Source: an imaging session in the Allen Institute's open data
# Most interneurons in upper visual cortex fall quiet as gratings get stronger and faster

A strong visual stimulus might be expected to recruit a great deal of inhibition. In this patch of mouse primary visual cortex, most inhibitory neurons did the opposite. They were more active in front of a blank grey screen than in front of a high-contrast grating, and the faster the grating drifted, the quieter they became. At the highest speed, four in five were suppressed. A handful of cells, most at one depth, went the other way and were most active just when their neighbours were least.

A second influence acted on the same cells from within. The mouse ranged from running to spells of stillness in which the inhibitory network pulsed about once a second. Those slow waves left the average activity of the interneurons almost unchanged, but handed it to a different set of cells.

## The cells and the experiment

Cortical interneurons come in several families. Parvalbumin cells inhibit the cell bodies of excitatory neurons. Somatostatin cells inhibit dendrites and also other interneurons. VIP cells mainly inhibit somatostatin cells, and neurogliaform cells spread slow inhibition through the uppermost layers. Because these families inhibit each other, driving one can silence another.

Here all of them were targeted with the calcium indicator jGCaMP8s, in one male mouse nearly seven months old. The recording follows 528 cell bodies in eight planes, from 34 to 340 µm deep, in a column 400 µm wide. That spans layer 1 and layer 2/3 and approaches layer 4. The cells' molecular types are not known, so every assignment to a family below is a guess.

The mouse watched passively for an hour, with no task, and ran for 8% of the time. Gratings drifted in eight directions for 2 s each, with 1 s of grey between them and an occasional blank trial. One kind of block varied contrast from 5 to 80% at a drift rate of 1 Hz. The other varied drift rate from 1 to 15 Hz at 80% contrast. Each was shown twice, with six minutes of grey at the midpoint. The logged stimulus times ran 20 s early and were shifted to match, and the order of the conditions was inferred from the cells' responses.

Percent changes are in fluorescence, relative to each cell's level during the long grey period. Visual responses refer to the last second of a grating, with the mouse still. "Neuropil" means the surrounding mesh of inhibitory axons and dendrites, whose light mixes with that of the cell bodies.

## Contrast and speed each turn the majority down

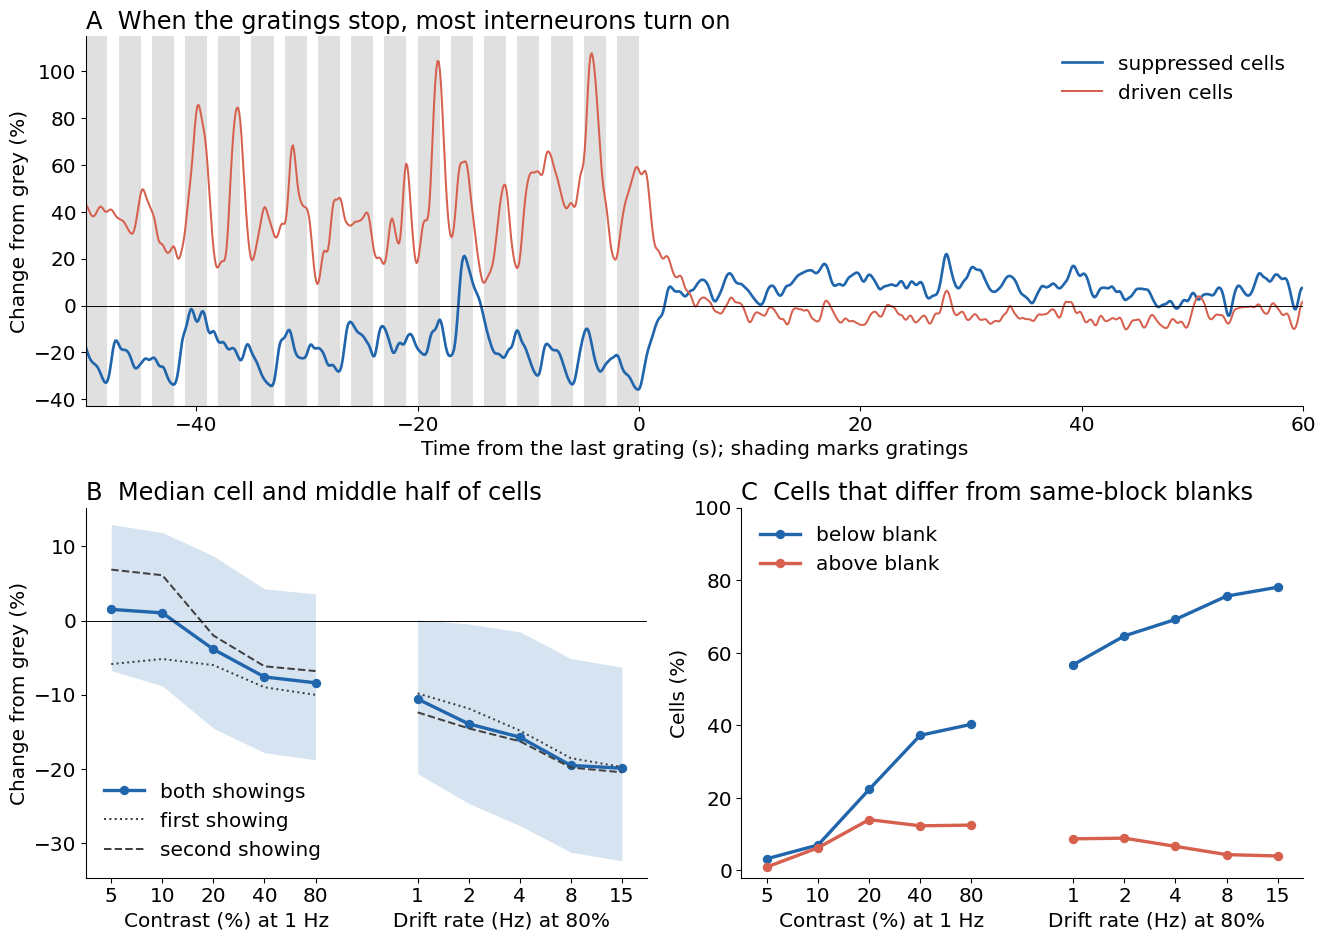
Faint gratings left the typical interneuron near its grey level. Suppression set in at about 20% contrast, and at 80% the median cell was 8% below grey. Speed then doubled the effect, from about 10% below grey at 1 Hz to nearly 20% below at 8 and 15 Hz. The speed effect repeated closely, whereas the contrast effect grew from 4 percentage points on the first showing to 14 on the second. The share of cells significantly less active than on blank trials in the same blocks rose from 3% at the lowest contrast to 40% at the highest, and to 78% at 15 Hz. Calcium events, a rough stand-in for spiking, fell to a third of their grey level during the fastest gratings.

A core of 326 cells, 62% of the population, was suppressed by both slow and fast gratings. Their decline was half complete in about 0.6 s and took more than 2 s to reverse. They therefore never fully recovered between gratings, and entered each trial of the speed blocks already 12% down. When the gratings stopped altogether, they overshot by 7% for the first minute and then stayed high for the remaining five.

A wandering baseline cannot explain this, because blank trials scattered through the speed blocks reached or slightly exceeded the level of the long grey period. Nor is it borrowed from the neuropil: in three quarters of cells the cell body lost more light than its surroundings did. Fast gratings also suppressed more than slow ones while the mouse ran. One observation is less tidy. In the opening seconds of grey, and on blank trials in the first block, the core cells were 5 to 7% below their later grey level. The image was still settling early on, but part of the high activity on grey may be a lasting after-effect of stimulation.

Suppression by contrast is known in VIP cells, which respond to faint gratings while somatostatin cells respond to strong ones (Millman et al., 2020, eLife). VIP cells are a minority of interneurons, however, so the suppression here probably includes other families. That contrasts with a survey of identified cells, in which brief patches of grating mainly excited every family except the small Sncg group (Bugeon et al., 2022, Nature). The longer, coarser gratings and mostly resting mouse of this session may account for the difference, and calcium imaging may under-report the fast-spiking parvalbumin cells. A plausible mechanism is that a few driven interneurons inhibit both excitatory cells and other interneurons, so that the majority lose their local excitation as well. Excitatory cells were not recorded, so this remains untested.

## Nine cells, most at one depth, climb as the rest fall

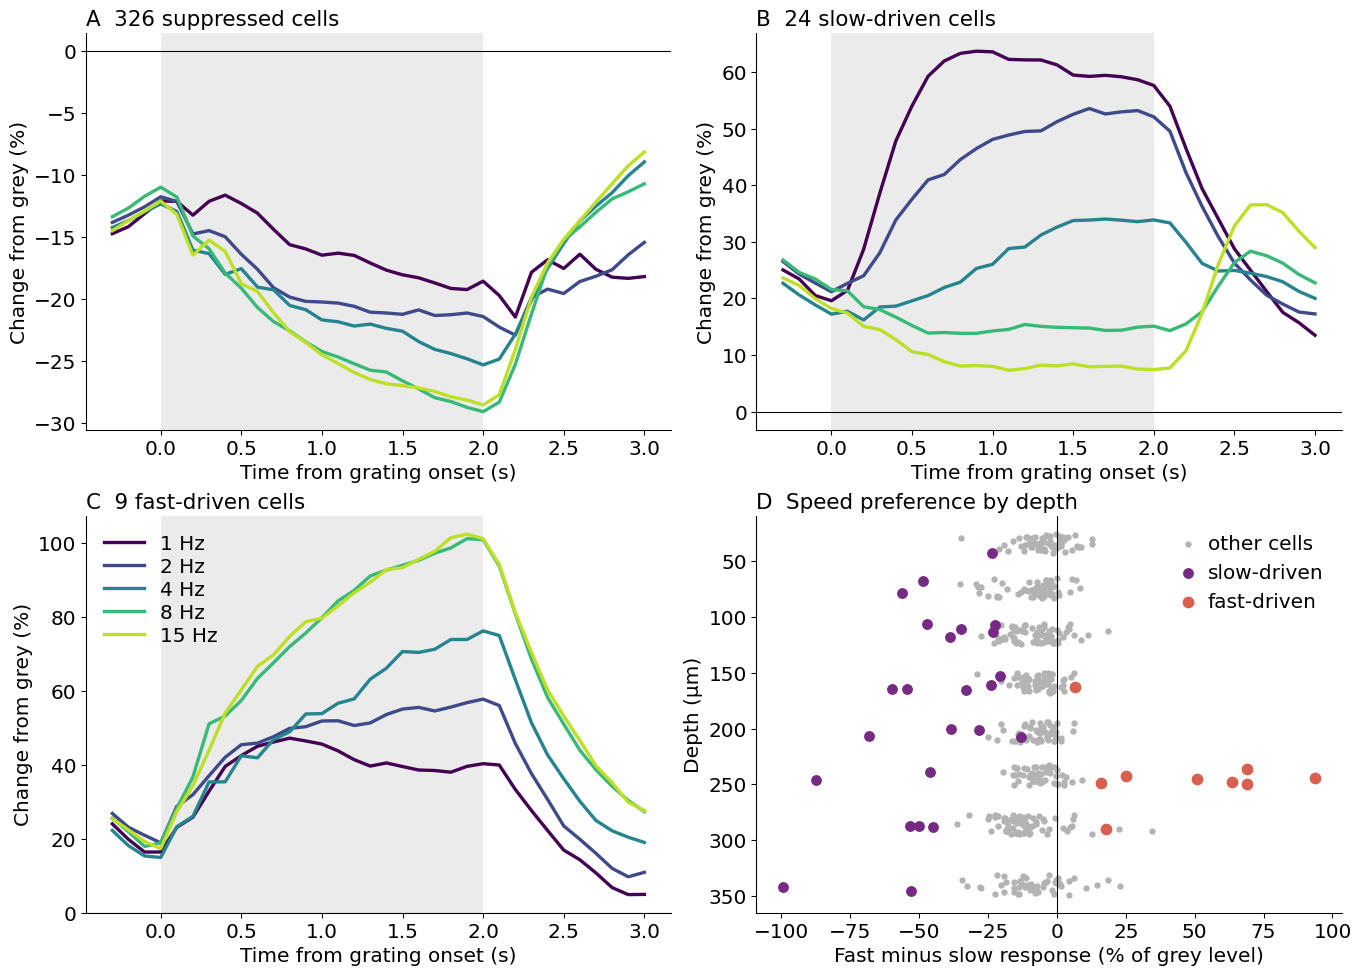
Averaged over directions, strong gratings excited at most 73 cells, 14% of the population. The 33 clearest cases, whose responses were visible with or without subtracting the neuropil, divided by speed.

Twenty-four preferred slow drift, and they occurred at all eight depths. Their response grew with contrast and reached 60% above grey at 1 Hz, but shrank to 8% at 15 Hz. They cared about direction, which explained a median 30% of their response variance. Fast gratings seemed to hold them down, because when a 15 Hz grating ended they leapt from 7% to 37% above grey within 0.6 s.

The other nine preferred fast drift. They rose 40% above grey at 1 Hz and 93% at both 8 and 15 Hz. Direction explained only 7% of their variance. At 1 Hz their response peaked within the first second, whereas at high speeds it kept climbing until the grating ended. The preference was stable: every fast-driven cell picked from one half of the session preferred fast gratings in the other half too.

Seven of these nine lay in the plane 242 µm deep, a concentration that chance would produce less than once in a thousand times. They were separate cell bodies, about 50 to 240 µm apart. Suppression still dominated that plane, where fast gratings lowered 38 of 61 cells. A more lenient count gives 17 fast-driven cells, 14 of them at 242 µm or deeper, so the band may be thicker than it looks.

Both groups could be somatostatin cells, which tend to prefer large, high-contrast stimuli (Dipoppa et al., 2018, Neuron; Millman et al., 2020). The climbing response would suit the facilitating excitatory synapses typical of that family, although the slow indicator also contributes to it. My guess is that the fast-driven cells are a distinct subtype in lower layer 2/3 that helps to silence the majority. The evidence for that last step is weak. Across repeats of the same fast grating, the more they rose, the further the suppressed cells fell (correlation −0.40), and this did not hold for slow gratings (+0.23). But the negative relation vanished without neuropil subtraction (−0.04).

## The network rings during and after slow gratings, but not fast ones

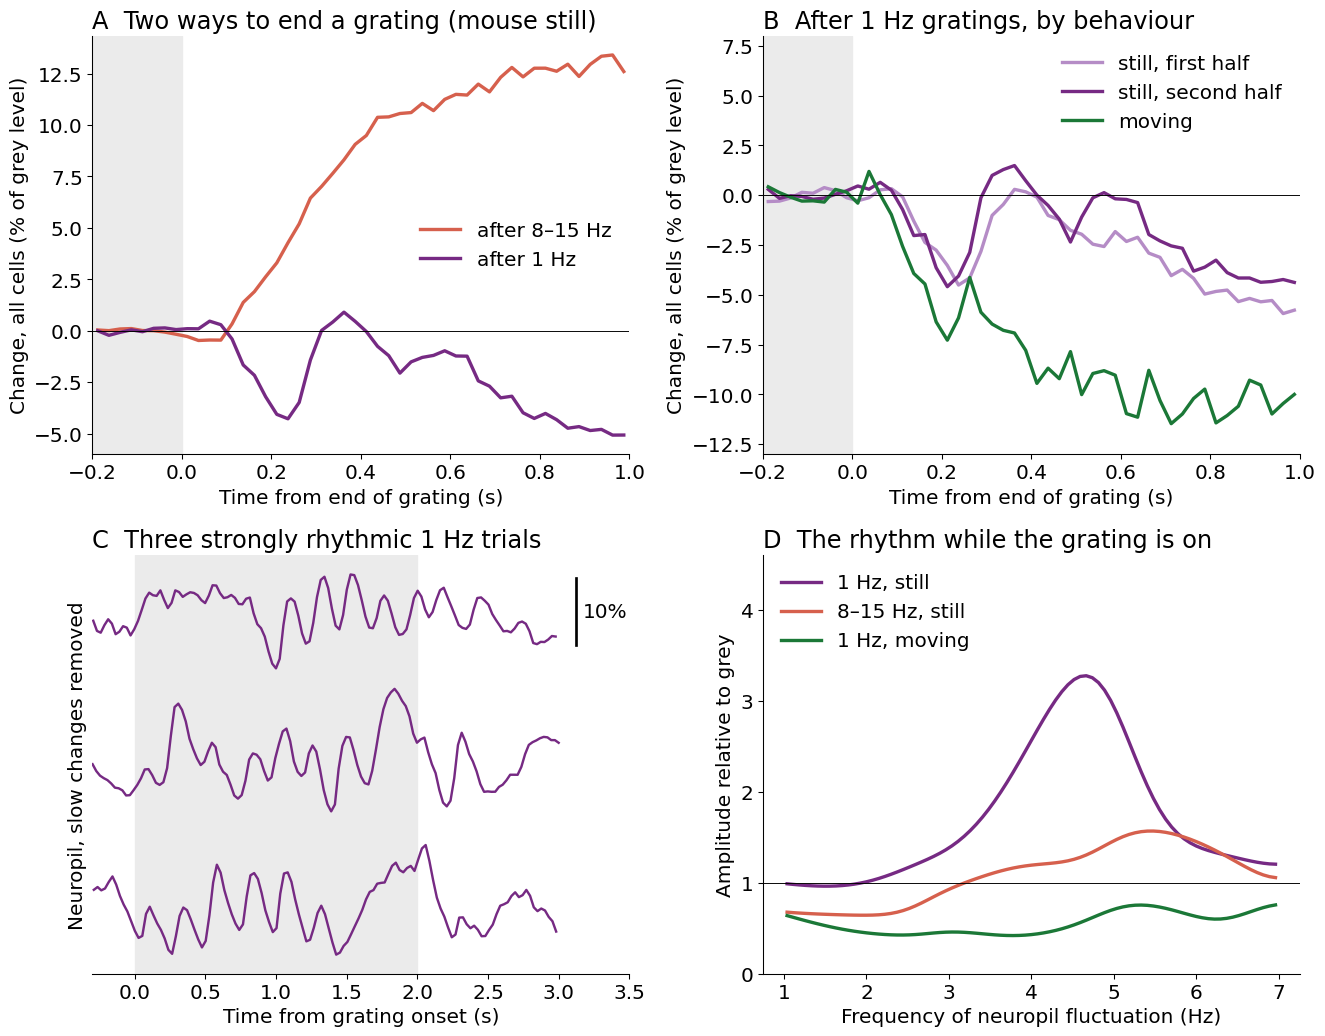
The same grey screen had different effects depending on what it replaced. After an 8 or 15 Hz grating, the population began to recover within about 0.1 s and had gained 10% by half a second. In all, 89% of cells rose. This looks like release from a suppression that needs the stimulus to sustain it.

After a strong 1 Hz grating, activity instead fell further and oscillated. It dropped by 4 to 5% at 0.24 s, rebounded at 0.36 s, dipped again at 0.49 s and made a weak second crest near 0.6 s. That is about two cycles at 4 Hz, timed consistently enough to survive averaging over 277 trials. The pattern appeared in both halves of the session, more clearly in the second. On the 33 trials when the mouse was moving, the first dip remained, but the rebound was small and no second crest was evident.

The rhythm was already running before the grating ended. During strong 1 Hz gratings the neuropil oscillated at 4 to 5 Hz, with timing that varied from trial to trial and so averaged away. Its fluctuations between 3 and 5 Hz were 2.3 times their size on grey, and about as large as just after the grating. They were only 1.1 times the grey size during fast gratings, and half of it when the mouse moved during slow ones.

Mouse visual cortex is known to produce a 3–5 Hz rhythm tied to the loop between thalamus and cortex (Nestvogel and McCormick, 2022, Neuron). Familiar stimuli evoke a similar one (Gao et al., 2021, Journal of Neuroscience). The ringing here probably belongs to that family. What this session adds is its dependence on speed. Slow gratings seem to sustain the rhythm in a resting animal, and their removal resets its timing. Perhaps fast gratings deliver input too often for the loop to swing at its own pace.

## Slow waves change which interneurons are active

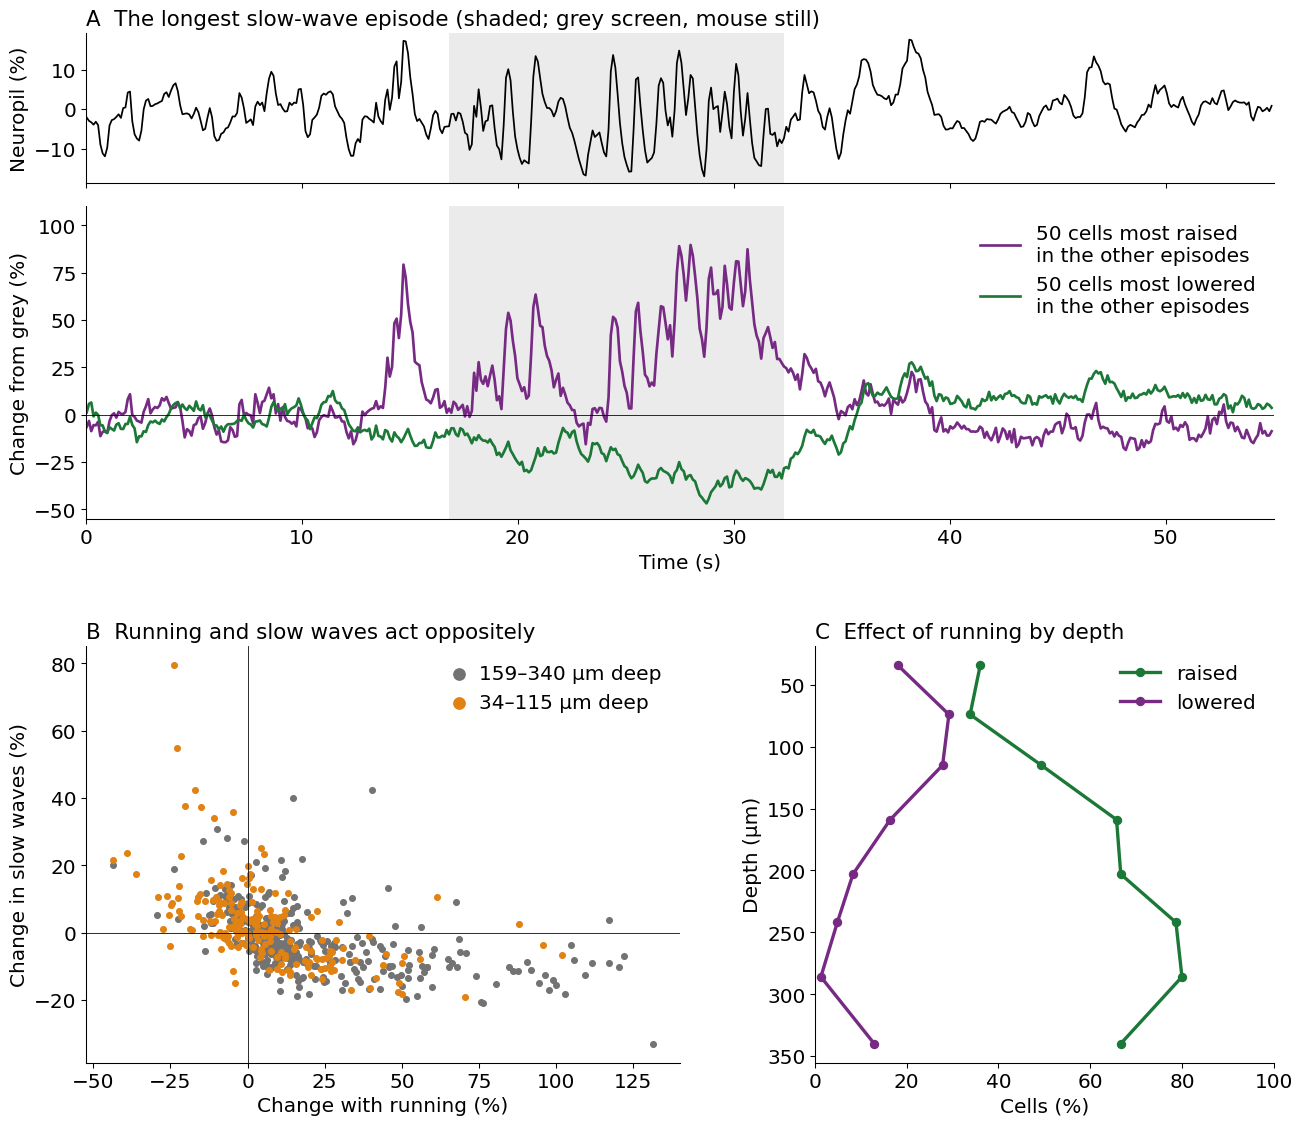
On 24 occasions the inhibitory neuropil broke into large waves, roughly one per second and about twice the size of its usual fluctuations at that pace. These episodes were the extreme of a continuum, so their number depends on where the line is drawn. They lasted 3 to 16 s, with a median of 6 s, and filled 4% of the session. The waves involved the entire imaged depth, with a correlation of 0.96 between the top and bottom planes, against 0.91 at other times. They came only when the mouse was still. About four in five fell in the contrast blocks, whose 1 Hz gratings may have encouraged them, and nearly all the rest arose on grey.

Averaged over all cell bodies, activity during an episode changed by less than 1%. That constancy hid an exchange. Activity rose in 145 cells (27%) and fell in 202 (38%), typically by 9 or 10% in either direction. The two most strongly recruited cells, both in the upper 115 µm, rose by 55 and 79%. In the longest episode, the recruited cells surged on each wave while the opposing cells sank steadily for about ten seconds.

Cells kept their roles. The pattern of rises and falls correlated at 0.93 between alternate episodes, and at 0.83 between episodes on grey and episodes during gratings. Nearly nine in ten of the affected cells showed the same change without neuropil subtraction.

The episodes tended to sit within longer lulls. The cells that running excites were below their average resting level before about 80% of episodes and after a similar share, compared with 60% of random still moments. Drowsiness is the natural reading, but without pupil or electrical measurements it cannot be confirmed.

## Running reverses that exchange, and favours deeper cells

Compared with the same kinds of grating seen at rest, running raised activity in 60% of cells, by a median of 19%. It lowered activity in about 15%, by a median of 12%. These effects came from only six bouts, but repeated between the two halves of the session (correlation 0.95). They were largely the mirror image of the slow waves, with a rank correlation of −0.66 across cells. Since the waves occurred in a motionless animal, movement of the brain is an unlikely explanation for this shared pattern.

Depth mattered. At 203 µm and below, running excited 74% of cells and suppressed 6%. In the upper 115 µm it excited only 40% and suppressed 25%. Deep cells gained more than shallow ones in all six bouts. The suppressed cells stayed dim for 20 to 30 s after running ended, which could reflect lingering arousal or a change in blood flow, and about a quarter dimmed only after neuropil subtraction. They did, however, behave as a group when the mouse sat still before the grey screen. Their pairwise correlation averaged 0.30, three times the population average, while their correlation with the running-excited cells averaged zero.

Bugeon and colleagues found a similar axis from running to synchronised rest, and showed that a subtype's position on it follows its gene expression, including its acetylcholine receptors. Cells favouring rest included parvalbumin basket cells, one kind of neurogliaform cell and the putative VIP cells of layer 1. The last two are good candidates for the shallow group here, and opposite responses to acetylcholine are a possible mechanism.

A cell's response to running said little about its response to fast gratings. The rank correlation was 0.08 with responses measured from the long grey period, and 0.2 to 0.3 from blank trials. Those gratings suppressed most of both the running-excited and the running-suppressed cells. Vision and behavioural state thus divide this population along largely different lines.

## Direction preferences are weak but lasting

Suppression did not erase information about the stimulus. With strong, slow gratings, 78% of cells distinguished between directions, although direction explained only 8% of the median cell's response variance. For most of the suppressed core, the "preferred" direction was merely the one that suppressed them least.

Of 221 cells tuned in the first half of the session, 55% had exactly the same best direction in the second half, against 20% expected by chance. Their tuning curves had a median correlation of 0.76 between halves. Together, the cells' responses in one half identified which of eight directions was shown on 90 to 96% of trials in the other. Weak, stable preferences are what would be expected if each interneuron pools a fixed and slightly uneven sample of tuned excitatory cells.

Unexpectedly, 41% of tuned cells favoured the same direction, and the bias appeared at every depth. It may not be purely visual. Tiny movements of the wheel also varied with direction. Allowing for their size left the bias intact, but on the stillest half of trials only 11 to 24% of cells favoured that direction, depending on how stillness was judged. The bias rode on a single fluctuation shared across the population. With that set aside, preferences spread almost evenly and 71% of cells remained tuned.

## Partners at rest remain partners during vision

Pairs of cells that fluctuated together on the grey screen also varied together from one repeat of a grating to the next. Across pairs, the two measures correlated at 0.66. Activity on grey was a much poorer guide to whether two cells liked the same gratings (0.23). The two strongest patterns of spontaneous activity both resembled the pattern produced by running (rank correlations of 0.56 and 0.65), even though the mouse never ran during the grey period. Much of the shared spontaneous activity therefore probably reflects small shifts of internal state. It was not wholly separate from vision, since the strongest pattern also resembled the suppression by fast gratings (0.3 to 0.5).

Distance mattered only modestly. Within a plane, the average correlation on grey fell from 0.17 for neighbours within 50 µm to 0.12 for cells more than 300 µm apart. It fell somewhat more with depth, from 0.14 within a plane to about 0.08 across the full column. Inputs shared by cells of the same type, spread across the whole column, would explain this better than small local clusters.

## What this session suggests

In this mouse, three influences acted differently on the upper-layer interneurons. Strong, fast gratings lowered their mean fluorescence by 16%, and the cells that brightened made up only about a fifth of what the others lost. Running raised the mean by 14%, mostly through deeper cells. Slow waves left it unchanged but moved activity toward a group enriched near the surface. Whether excitatory neurons received less inhibition during fast gratings is unknown, because a few strongly connected cells can outweigh many quiet ones. The clearest prediction concerns the fast-driven cells near 240 µm. If they are a true subtype, they should share a molecular identity and turn up at a similar depth in other mice.

